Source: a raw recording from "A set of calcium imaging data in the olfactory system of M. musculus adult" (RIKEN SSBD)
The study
The authors use two-photon calcium imaging in living adult mice to record sensory neurons, their axon terminals in glomeruli, and mitral/tufted cells, comparing activity during nasal airflow and during odors at several dilutions.

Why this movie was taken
It is one recording of a series of odor trials, not chosen for what it shows, so it may be uneventful. The mouse is tracheotomized, with artificial sniffing at one cycle per 0.6 s (inferred). GCaMP3 (brighter when calcium rises) reports mitral/tufted cells, inferred to be their dendrites in glomeruli. The odor is methyl benzoate 1:100 (from the file name); onset at about 55 s is only inferred, and offset is not given. Both panels show the same 509 x 509 µm field. Left: fluorescence. Right: dF/F against the mean of 48-53 s (black no change, red to yellow to white increase, blue to cyan decrease). 88 frames, 0.429 s apart, 39.9 to 77.3 s of an 81 s recording. A 3-frame running mean and blur soften fast or fine changes; single sniffs are not resolved, flicker may be aliasing, and motion and bleaching are uncorrected.

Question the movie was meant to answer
Does mitral/tufted cell calcium change around the odor, and if so where, when and in which direction?

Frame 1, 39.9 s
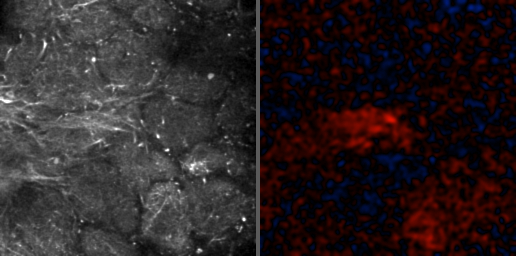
Mitral and tufted cells, the output neurons of the olfactory bulb, appear to be fluctuating already before the odor, with some regions holding more calcium than they will at 48-53 s. Their GCaMP3-filled dendrites probably make up the rounded, dim patches of neuropil, each likely a glomerulus, separated by darker borders where other cell bodies and vessels would lie. From other work, sensory axons carrying one receptor type converge on a glomerulus and release glutamate onto these dendrites, while periglomerular and short-axon cells shape the response through inhibition. Sensory neurons also respond to the mechanical force of airflow, so artificial sniffing alone can drive the circuit. Methyl benzoate will test whether odor input adds to that drive, or suppresses it, and in which glomeruli.

Calcium is modestly raised where the bundle of bright fibers ends, and more weakly in the glomerulus with conspicuous branching dendrites and its neighbors. Most other neuropil shows only mixed, noise-like deviations. Because the increase follows anatomical territories, uniform bleaching alone cannot explain it; slow, airflow-driven or spontaneous activity is plausible. Tissue shift could still contribute, especially along the bright fibers, and one frame cannot show whether the calcium is rising or falling.

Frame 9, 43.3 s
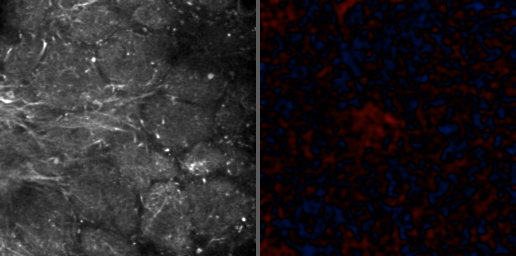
Mitral and tufted cell dendrites are losing calcium before any odor arrives, and the two active territories decline on different schedules. At the fiber ends calcium falls by about half by 40.3 s, then lingers as a weaker, more compact patch; the first frame is less averaged, so part of that step may be a single sniff showing through. The glomerulus with branching dendrites instead brightens almost to its outline, peaks at 40.8 s, then fades unevenly, with a second small rise at 42.5 s, to near its 48-53 s level by 43.3 s.

A rise filling one glomerulus suggests its dendrites are active together; from other work, shared sensory input, glutamate spillover and gap junctions couple sister cells. The decline spans several sniff cycles, so it probably reflects waning drive or growing inhibition rather than GCaMP3 decay alone. Different timing argues against bleaching or one field-wide drive acting equally everywhere, and the stable anatomy makes a large tissue shift unlikely. Glomerulus-specific airflow sensitivity or spontaneous bursting both remain possible. Odor responses must therefore be judged against this wandering baseline.

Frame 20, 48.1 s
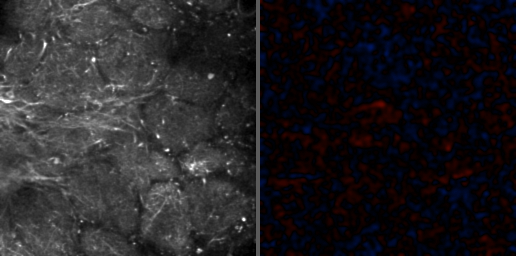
Mitral and tufted cells of the branching-dendrite glomerulus have settled near their 48-53 s level, where calcium ripples weakly and regularly, still without odor. Small rises at 43.8, 45.5 and 46.8-47.2 s alternate with lows, about every 1.5 s. That is the spacing expected if activity follows the 0.6 s sniff and is sampled every 0.43 s, so airflow probably excites this glomerulus on each sniff, with averaging hiding most of the swing. From other work, airflow-evoked spiking of sensory neurons helps set glomerulus-specific basal activity in awake mice (PMC13116878).

The compact glomerulus at the lower border behaves differently: it rises once, at 45.9-46.3 s, and has faded by 47.2 s, while its neighbors stay near or slightly below baseline. Its dendrites are probably recruited together through shared excitation, then curbed by local inhibition. Single bursts and sniff-locked ripple thus seem to coexist. Calcium at the fiber ends wavers and stays only weakly elevated. At 48.1 s, thin paired increases and decreases along some fibers more likely reflect slight tissue movement than calcium.

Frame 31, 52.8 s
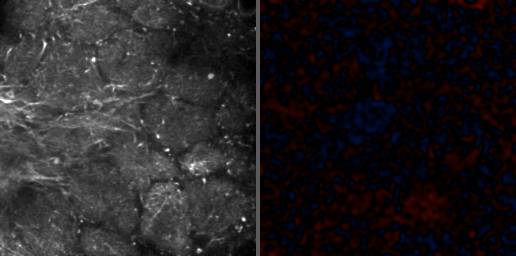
Mitral and tufted cells in the rounded glomerulus above the fiber ends produce a small but cleanly bounded burst, still before the inferred odor onset. It is quiet at 49.8 s, rises at 50.2 s, fills with calcium to its outline at 51.1 s, and is back near baseline by 51.9 s. The burst reaches less than half the size of the branching-dendrite rise at 40.8 s, and shows no sniff-like rhythm. Its sharp borders and the stable anatomy point to shared recruitment of its dendrites, probably by glutamate, with local inhibition helping to end it. Averaging may stretch a still briefer event.

Calcium at the fiber ends peaks at 48.5-48.9 s, drops by 49.8 s and stays low on average. Because this fall precedes the neighboring burst and outlasts it, lateral inhibition from that burst cannot explain it alone. The branching-dendrite glomerulus dips at 51.1 s and rises modestly at 52.8 s, continuing its 1.5 s ripple, so sniff-locked airflow drive explains it better than separate bursts. Since all this activity is part of the 48-53 s reference, small decreases need not mean inhibition.

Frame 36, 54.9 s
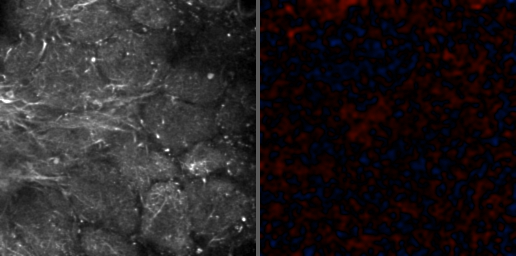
Mitral and tufted cells remain in their restless pre-odor state, with weak calcium changes confined to individual glomeruli and no clear odor response by 54.9 s. The branching-dendrite glomerulus loses its modest rise after 53.2 s, dips in its lower part at 54.1 s and recovers by 54.5 s. Meanwhile its bright-dendrite neighbor, toward the fiber ends, rises to a small peak at 53.7 s and then fades. Both keep the 1.5 s ripple expected of sniff-locked activity but peak at different phases, so airflow arriving at different points of the sniff cycle explains the sequence without lateral inhibition. The compact glomerulus on the lower border, which burst at 46.3 s, rises again at 53.7-54.1 s and is fading by 54.9 s.

Calcium at the fiber ends recovers from its low by 53.2 s, wavers, and is slightly raised at 54.9 s, so the earlier decrease was not lasting suppression. Dendrites at the upper border show a rise that strengthens slightly from 54.1 to 54.9 s. Because it begins before the inferred onset, it may be spontaneous or airflow-related, or slight movement of bright fibers; early odor drive cannot be excluded.

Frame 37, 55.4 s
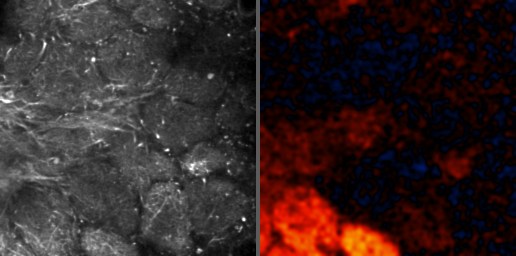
Mitral and tufted cells now respond strongly, most likely to methyl benzoate: within one frame, calcium rises together in the large glomerulus at the lower-left corner and, more strongly at first, in the compact glomerulus beside it on the lower border. The rise fills both territories, and their dendrites stand out in raw fluorescence, so it far exceeds the earlier bursts. The pair fires at the same recording time in neighboring trials 7 and 9, so it is locked to the stimulus schedule rather than spontaneous. Probably sensory axons whose receptors bind the odor release glutamate here, and shared excitation recruits the sister dendrites. Frame averaging blurs the exact start and probably understates the jump.

The response is selective: the large glomerulus just above this pair stays near baseline, arguing against movement or a general airflow effect. Weaker rises appear in the fiber region and the bright-dendrite glomerulus. The upper-central neuropil stays slightly below baseline, which could be early inhibition, but the dip predates this response and is weak. The small upper-border rise neither grows nor fades as the main response begins, so it gives no sign yet of odor drive there.

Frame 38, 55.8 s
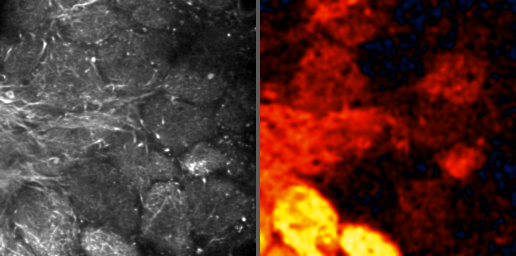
Mitral and tufted cells are now recruited across much of the field, in graded fashion. The lower-left pair intensifies to by far the strongest response, brightening in raw fluorescence too, while calcium climbs in the fiber region, the bright-dendrite glomerulus and several territories near baseline one frame ago. The latter include the glomerulus at the upper border, whose rise matches the bright-dendrite one along its brightest dendrites, one in the upper-central neuropil, and one between the bright-dendrite glomerulus and the upper border. The earlier dip there was thus not sustained inhibition; only rounded neighbors stay slightly low.

The pair probably receives the receptor input best matched to the odor. Weaker glomeruli lag by about a frame, perhaps because lower-affinity axons or indirect excitation reach threshold later, although averaging makes the delay imprecise. Fiber calcium may be spikes invading dendrites that leave active glomeruli, or light from out-of-focus neuropil. The large glomerulus above the pair still stays near baseline and the branching-dendrite one barely rises, so recruitment remains selective, arguing against spillover or scattered light as the main cause.

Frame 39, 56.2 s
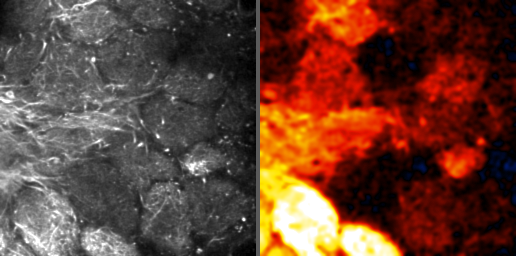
Mitral and tufted cells are still building their odor response, but glomeruli now climb at different rates. Calcium in the lower-left pair reaches the top of the dF/F scale, so its further growth is clipped. The glomerulus at the upper border and the fiber region rise most clearly among the weaker responders. The bright-dendrite glomerulus gains about half again, mostly along its brightest dendrites, while the territory between it and the upper border gains least. Continued receptor input over successive sniffs, plus recurrent excitation, probably sustains the climb; where it slows, input may be weaker or local inhibition may already balance it. GCaMP3's slow kinetics and averaging also stretch the rise.

Fiber calcium strengthens in streaks along individual processes, favoring activity in the fibers themselves over out-of-focus light alone. The large glomerulus above the pair stays near baseline, and the rounded upper-central neighbor loses its slight dip, so strong neighbors are not visibly deepening suppression. The upper border's strong recruitment, only a frame or so behind the pair, leaves open whether its faint rise before 55 s was early odor drive.

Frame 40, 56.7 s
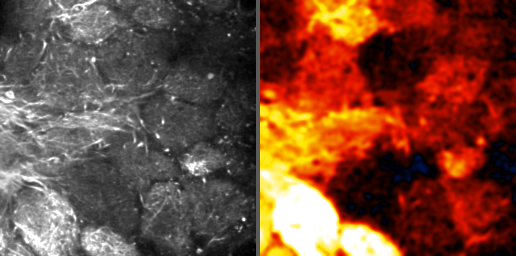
Mitral and tufted cells now extend the odor response to late-joining glomeruli, over a second after the lower-left pair fired. The glomerulus beside the branching-dendrite one, on the side away from the pair, was close to baseline at 56.2 s and now fills with calcium, as does the rounded one next to the active upper-border glomerulus. The branching-dendrite glomerulus itself barely changes, so calcium steps at their shared border, favoring separate receptor inputs over spread from the pair. Late recruitment may reflect weaker input summing over sniffs, or slow indirect excitation.

Earlier responders keep climbing. The bright-dendrite glomerulus still gains, but by a smaller step than in either of the last two frames, so its input is probably approaching balance with adaptation or inhibition.

The large glomerulus above the pair still stays near baseline, while the neuropil between it and the bright-dendrite glomerulus dips slightly further. Lateral inhibition could hold cells down there, but the decrease is close to noise. The rounded upper-central neighbor has moved slightly above baseline, so nothing suppresses it now.

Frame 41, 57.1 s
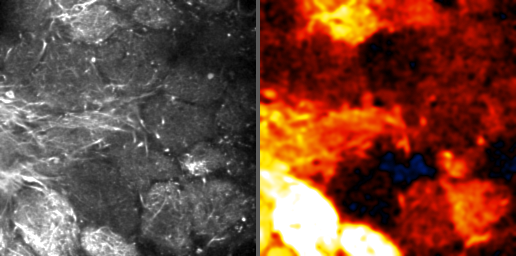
Mitral and tufted cells now diverge: some glomeruli are still being recruited while several weaker, earlier responders already lose calcium. The late-joining glomerulus beside the branching-dendrite one strengthens to its outline, and the branching-dendrite glomerulus itself now rises modestly, so its input is probably weak or delayed rather than absent. Meanwhile calcium falls in the fiber region, by about a fifth, and more steeply in the upper-central neuropil and the territory between the bright-dendrite glomerulus and the upper border. The bright-dendrite glomerulus fades on its outer side but keeps a raised core along its brightest dendrites, so its cells are not all equally driven.

Opposite changes within one frame rule out a uniform brightness shift. The falls are several times larger than the sniff-related ripple seen before the odor, so the ebb between sniffs is an unlikely cause; growing inhibition and adapting sensory input remain.

The dip beside the bright-dendrite glomerulus deepens and spreads through its territory, making genuine suppression more plausible than I allowed, although it remains small. The lower-left pair stays clipped, so any change there is hidden.

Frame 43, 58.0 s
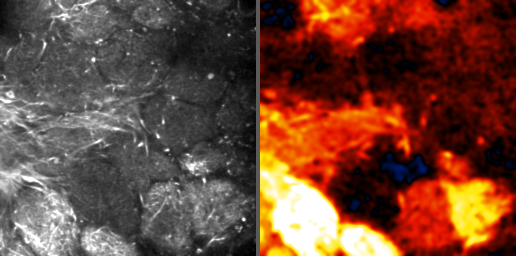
Mitral and tufted cells shift the response toward late-recruited glomeruli while early, weaker responders subside. The late-joining glomerulus climbs steeply by 57.5 s and further by 58.0 s, brightening in raw fluorescence and ranking second only to the lower-left pair. The pair is still clipped in dF/F, but its raw fluorescence has stopped growing and slips slightly, so it has probably passed its peak. The branching-dendrite glomerulus also rises to its outline but stays much weaker, keeping a sharp step at their border. Each glomerulus's dendrites are thus probably driven by their own receptor input, with the late one building over sniffs through slowly accumulating drive or recurrent excitation.

Over the same frames the upper-border glomerulus loses more than half of its rise outside its brightest dendrites, and the upper-central neuropil sinks toward baseline, while the fiber ends hold. This divergence outlasts one sniff and greatly exceeds the sniff ripple, favoring adaptation or growing inhibition.

The dip beside the bright-dendrite glomerulus persists but shrinks slightly as nearby glomeruli climb, so inhibition scaling directly with their activity looks doubtful.

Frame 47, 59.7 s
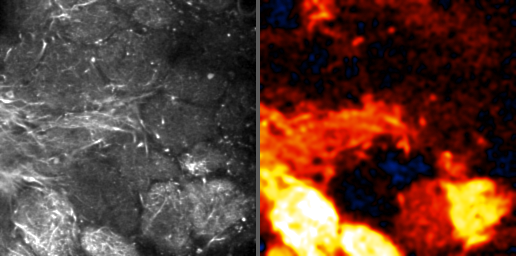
Mitral and tufted cells now narrow the odor response to a few sustained glomeruli. The upper-border glomerulus loses most of its calcium by 58.8 s, keeping a small raised patch near its bright dendrites, and the weak rise across the upper neuropil fades too. The lower-left pair starts to decline, its clipped area breaking up from 58.8 s, whereas the late-joining glomerulus levels off at its high value and the branching-dendrite glomerulus falls only slightly.

Such unequal decay argues against bleaching or GCaMP3 kinetics alone; receptor adaptation, presynaptic inhibition of sensory terminals or local inhibition could each contribute. Fiber calcium largely holds, so those processes probably belong to cells still being driven.

The dip beside the bright-dendrite glomerulus persists, and a weak decrease now grows in the large glomerulus above the pair, previously near baseline. The upper-left corner neuropil also drops clearly below baseline by 58.8 s. Slow lateral inhibition fits, but lost spontaneous or airflow-driven activity would look similar.

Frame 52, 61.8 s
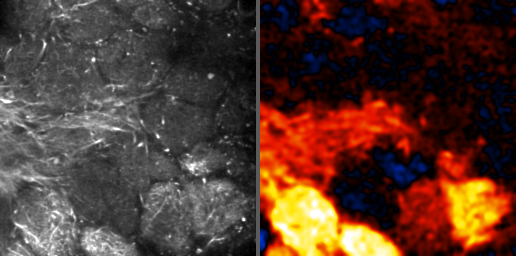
Mitral and tufted cells settle into a slowly waning response in the same few glomeruli, while weak decreases become more widespread. In the large lower-left glomerulus, calcium drops below the top of the scale across most of its area by 60.5 s, then declines more slowly; its compact partner fades less. The late-joining glomerulus has left its 59.2 s peak and loses about a fifth of its calcium. Fiber calcium falls gradually. Calcium held this long, well past GCaMP3's expected decay, suggests continuing odor drive under adaptation or inhibition.

The upper-border glomerulus itself, a strong responder until 58 s, falls below baseline from 60.5 s and stays there, while bright dendrites at its edge remain raised. Excitation followed by suppression in one glomerulus recurs in trials 7 and 9, so it is odor-linked. Inhibition could cause it, but in other work suppressed mitral/tufted calcium almost always came with reduced glutamate input (PMC8059884).

A compact spot near the fiber ends, about 20 by 10 µm and so probably one neuron's cell body, brightens steadily from about 58 s, unlike any glomerulus. The dip beside the bright-dendrite glomerulus persists.

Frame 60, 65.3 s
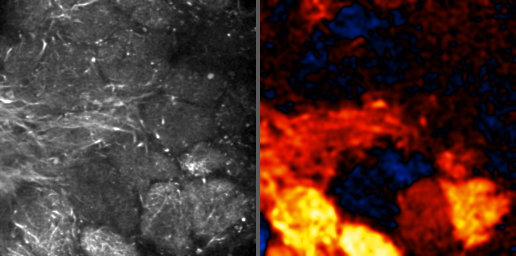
Mitral and tufted cells now let calcium fall slowly in almost every responding glomerulus, with no abrupt drop that would mark odor offset. The late-joining glomerulus continues the decline it began about 59.5 s, and the branching-dendrite one fades to a weak rise. The large lower-left glomerulus also wanes, while its compact partner holds best. Because late and early responders decline together, order of recruitment does not set the fading simply. Sensory adaptation is plausible: in anesthetized mice, glomerular habituation after prolonged odor was traced to reduced sensory-neuron responses rather than to synaptic rundown (PMC4585128). Several glomeruli also carry a ripple of about 1.5 s, as expected if each 0.6 s sniff delivers odor.

The large glomerulus above the pair shifts to a more even, slight decrease by 64.8-65.3 s, joining the persistent dips beside the bright-dendrite glomerulus and in the upper-border one. These persist or grow as the strong responders weaken, so slow inhibition or lost tonic drive fits better than inhibition tracking them moment by moment. Pre-odor calcium showed no matching downward drift, so bleaching explains little.

The single cell near the fiber ends stays bright, against the falling trend.

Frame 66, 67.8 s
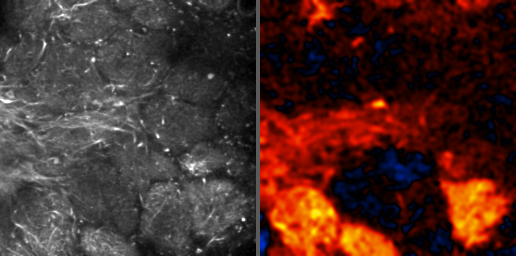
Mitral and tufted cells abruptly lose part of their odor drive at the end of this interval, the first candidate for odor offset, about 12 s after the response began. The large lower-left glomerulus changes little until 67.0 s, while its compact partner loses about a quarter of its calcium by 67.4 s; both drop clearly by 67.8 s. The branching-dendrite glomerulus, already fading, returns to about baseline, and fiber calcium falls modestly. The late-joining glomerulus does not share the drop and edges up, so its input or recurrent excitation outlasts the others, or inhibition on it lifts. The fall comes at nearly the same time in trials 7 and 9, so a chance lapse in drive is unlikely.

As the strong responses fall, the upper-border glomerulus, suppressed since 60.5 s, returns to baseline and its bright edge dendrites strengthen. Recovery argues against bleaching as the main cause of its suppression and fits release from odor-evoked inhibition or returning sensory drive. The dip beside the bright-dendrite glomerulus persists, however, so suppression does not lift everywhere together. The cell near the fiber ends keeps brightening.

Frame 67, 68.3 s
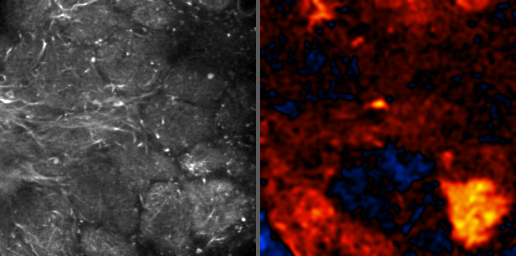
Mitral and tufted cells in the lower-left pair are still losing their drive, so the fall at 67.8 s was no brief lapse and odor offset is now the best explanation. Calcium in both glomeruli drops to a weak rise within one frame. The compact one, which had held best, falls below its larger partner, and fiber calcium fades along most of its length. A collapse this fast, close to GCaMP3's own decay, suggests the preceding plateau was held up by continuing sensory input rather than lingering indicator.

The late-joining glomerulus gains calcium instead, up about a tenth in one frame, ruling out a field-wide optical cause. A similar bump at this time in trials 7 and 9 suggests an odor-offset effect: inhibition may lift while its receptors release odor slowly or recurrent excitation outlasts input.

The rounded glomerulus along the upper border doubles its weak rise, in keeping with release from inhibition or returning airflow drive. Yet the dips above the pair and beside the bright-dendrite glomerulus deepen slightly, so whatever lowers calcium there outlasts the pair's strong activity.

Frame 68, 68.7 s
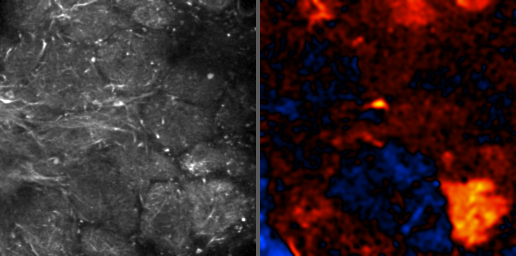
Mitral and tufted cells in the lower-left pair finish most of their recovery: calcium in the large glomerulus falls to faint patches and its compact partner is almost at baseline. Fiber calcium breaks into values around baseline, so most fiber activity ends with the pair's drive. The cell-body-sized spot near the fiber ends does not end with it and still gains calcium, so this neuron's slow signal is not simply the odor drive of the fibers around it.

The branching-dendrite glomerulus sinks below baseline, merging with the dips above the pair and beside the bright-dendrite glomerulus. Its sniff ripple contributes, but trials 7 and 9 also dip here, so lingering inhibition, spike-triggered potassium currents or weakened sensory input after the odor are plausible.

The late-joining glomerulus next to it gives back its brief gain but stays strongly raised with a sharp border, so persistent excitation remains confined to its own dendrites. Two upper-border glomeruli brighten further, the rounded one most, opposite to the lower field. The same rise follows the pair's collapse in both other trials, making it an odor-offset response: release from inhibition fits, and returning airflow drive is possible.

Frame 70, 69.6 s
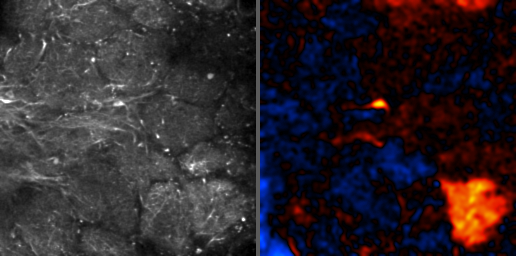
Mitral and tufted cells in the lower-left pair complete their return toward rest: only faint patches remain in the large glomerulus, and its compact partner sits around baseline. The fiber region slips slightly below baseline, probably because its spiking input has stopped, and the neuropil at the corner beyond the large glomerulus now lies well below it.

The upper-border rises also fade, first along the bright dendrites by 69.1 s, then in the neighboring rounded glomerulus by 69.6 s. They lasted about a second and a half and come at this moment in all three trials, unlike the pre-odor bursts, so a brief rebound after odor offset is the better reading. The branching-dendrite glomerulus returns to about baseline, but the dip beside the bright-dendrite glomerulus deepens.

The late-joining glomerulus keeps its high calcium while its surroundings settle, favoring prolonged local input or recurrent excitation. The bright spot near the fiber ends is an elongated body with a process leaving it, and the tissue around it has not shifted, so it is probably a single neuron, perhaps a superficial tufted cell, whose calcium still rises after the odor drive has stopped.

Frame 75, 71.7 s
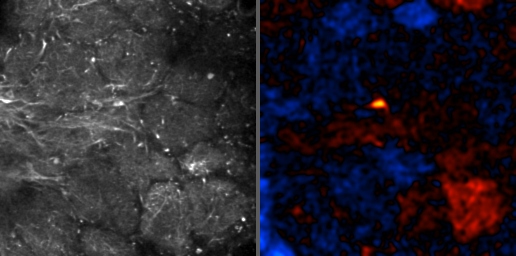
Mitral and tufted cells in the late-joining glomerulus, the last strong responder, now lose their drive: calcium falls across the whole territory from 69.6 s to a weak rise by 71.7 s, while its borders stay sharp. It halves about three seconds after the lower-left pair did, and more slowly, so excitation probably ebbs gradually here, as odor clears from its receptors or recurrent excitation runs down, rather than being cut off at once.

The branching-dendrite glomerulus climbs from around baseline to a weak rise from 70.9 s as its neighbor fades. Reduced inhibition could allow this, but it also rippled and burst before the odor.

The two upper-border glomeruli go from brief rebound to undershoot: the rounded one slips below baseline by 70.4 s and is far below it by 71.3 s, and the earlier strong responder beside it returns to the low level it held during the odor. Both undershoots recur in trials 7 and 9, so they belong to the odor's aftermath rather than to chance fluctuation; depressed sensory input or slow inhibition could produce them. The dip beside the bright-dendrite glomerulus persists. The single neuron near the fiber ends peaks at about 70.4 s and starts to decline.

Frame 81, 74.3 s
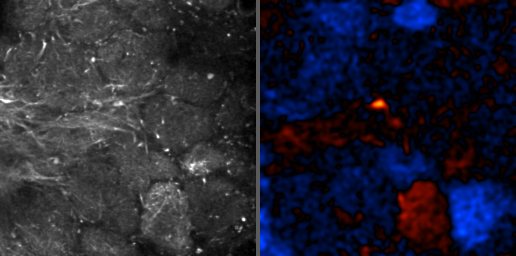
Mitral and tufted cells in the late-joining glomerulus go from excitation to a marked undershoot: calcium keeps falling through baseline, crossed at about 72.3 s, and levels off well below it by 74.3 s, with raw fluorescence dimming too. The fall is only slightly faster than before and does not pause at baseline. Going below the 48-53 s level implies the cells had tonic activity to lose. Spike-triggered potassium currents, lingering inhibition or depressed sensory input could silence them. Bleaching alone cannot explain a change this sharply bordered, and trials 7 and 9 undershoot the same way.

The branching-dendrite glomerulus rises to its outline by 72.6 s, wavers at 73.4 s, then strengthens by 74.3 s. The waver follows its 1.5 s sniff ripple on a rising mean, so it says nothing against mutual inhibition with its neighbor; returning airflow drive fits as well.

Weak calcium rises persist along the fibers, weakening bleaching as the cause of their earlier dip. Both upper-border glomeruli and the territory beside the bright-dendrite glomerulus stay low, and the single neuron near the fiber ends declines slowly, without any abrupt off step.

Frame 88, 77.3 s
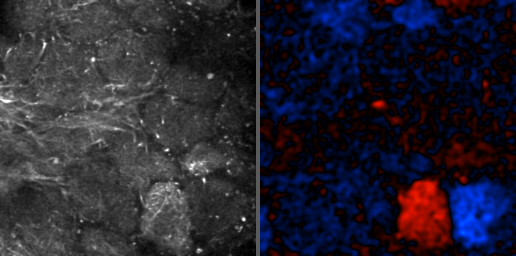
Mitral and tufted cells of the branching-dendrite glomerulus stay moderately active, rising and falling with the sniff-like rhythm seen before the odor, about nine seconds after the likely odor offset. Their calcium dims slightly by 75.2 s, recovers at 75.6-76.0 s, and is high to the outline at 77.3 s. The last jump comes about one ripple period later, and the final frame is less averaged, so it need not be a new burst; trial 7 ends with the same step and trial 9 with a drop. Airflow-driven excitation on a raised mean fits best.

The late-joining glomerulus stays well below baseline at a steady level, unmoved by its neighbor's swings, so moment-by-moment mutual inhibition looks unlikely. Suppression lasting over four seconds fits depressed input or lingering inhibition better than brief potassium currents. The rounded upper-border glomerulus starts to recover.

Calcium in the fibers and bright-dendrite glomerulus strengthens together around 76.0-76.4 s, then fades by 77.3 s, perhaps reflecting common input. The dip beside that glomerulus weakens, so bleaching cannot be its main cause. The slow single neuron has lost more than half its calcium. Odor drive thus leaves the circuit with activity redistributed.

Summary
Mitral and tufted cells send dendrites into glomeruli, where sensory axons probably excite them together and local interneurons restrain them. Before the odor (39.9-54.9 s), a few glomeruli burst weakly, and some, clearest in the branching-dendrite one, rippled every 1.5 s, as expected of activity locked to the 0.6 s sniff. At 55.4 s two lower-left glomeruli fired strongly, probably because their receptors best match methyl benzoate. By 55.8 s weaker glomeruli and the fibers had joined, and a late-joining glomerulus followed from 56.7 s, becoming second strongest by 58.0 s.

Upper-field responses faded by about 59 s, and the upper-border glomerulus then sank below baseline. The strongest glomeruli declined slowly, probably under continuing, adapting odor drive. The lower-left pair collapsed from 67.8 to 68.7 s, the likely odor offset, while two upper-border glomeruli rebounded briefly, then undershot. The late-joining glomerulus halved three seconds after the pair and fell below baseline from about 72.3 s. One cell-body-sized spot brightened slowly from about 58 s, peaking at 70.4 s.

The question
The movie answers largely yes. Calcium rises selectively by glomerulus: in the lower-left pair at 55.4 s, then in the upper border, the fibers and the late-joining glomerulus by 58.0 s. Onset (55.0-55.1 s) and the pair's half-fall (67.5-68.0 s) repeat in trials 7 and 9, so the response is stimulus-locked.

Decreases also occur. The upper-border glomerulus during the odor, and it, its rounded neighbor and the late-joining glomerulus afterwards, fall below baseline in all three trials. The faint decreases between responders repeat too, but are small, and inhibition, lost tonic drive or an optical effect of blood flow could cause them. Without recorded odor timing or a blank trial, attribution to methyl benzoate rather than a flow switch remains an inference, and single sniffs appear only as an aliased ripple.

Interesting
1. The late-joining glomerulus starts over a second after the pair, outlasts it by about three seconds, then undershoots. Slow receptor input or recurrent excitation, followed by depressed input or inhibition, could explain this. I am confident of the sequence, not the mechanism. Imaging sensory terminals and dendrites together, with GABA receptors blocked, would separate input from circuit effects.

2. The branching-dendrite glomerulus ripples at the rate expected for aliased sniffs, while the lower-left pair and rounded upper glomeruli show little before the odor. Airflow thus probably drives some glomeruli and not others. I am fairly sure of the ripple; stopping airflow or imaging faster would test its origin.

3. A 20 by 10 µm spot with a process, probably a single neuron, gains calcium for about 12 s, peaks two to three seconds after the pair collapses, and decays slowly. This repeats in trials 7 and 9, and the tissue hardly shifts. Persistent firing or slow calcium release could cause it; cell identity is a guess. Recording from it, or faster imaging, would tell.

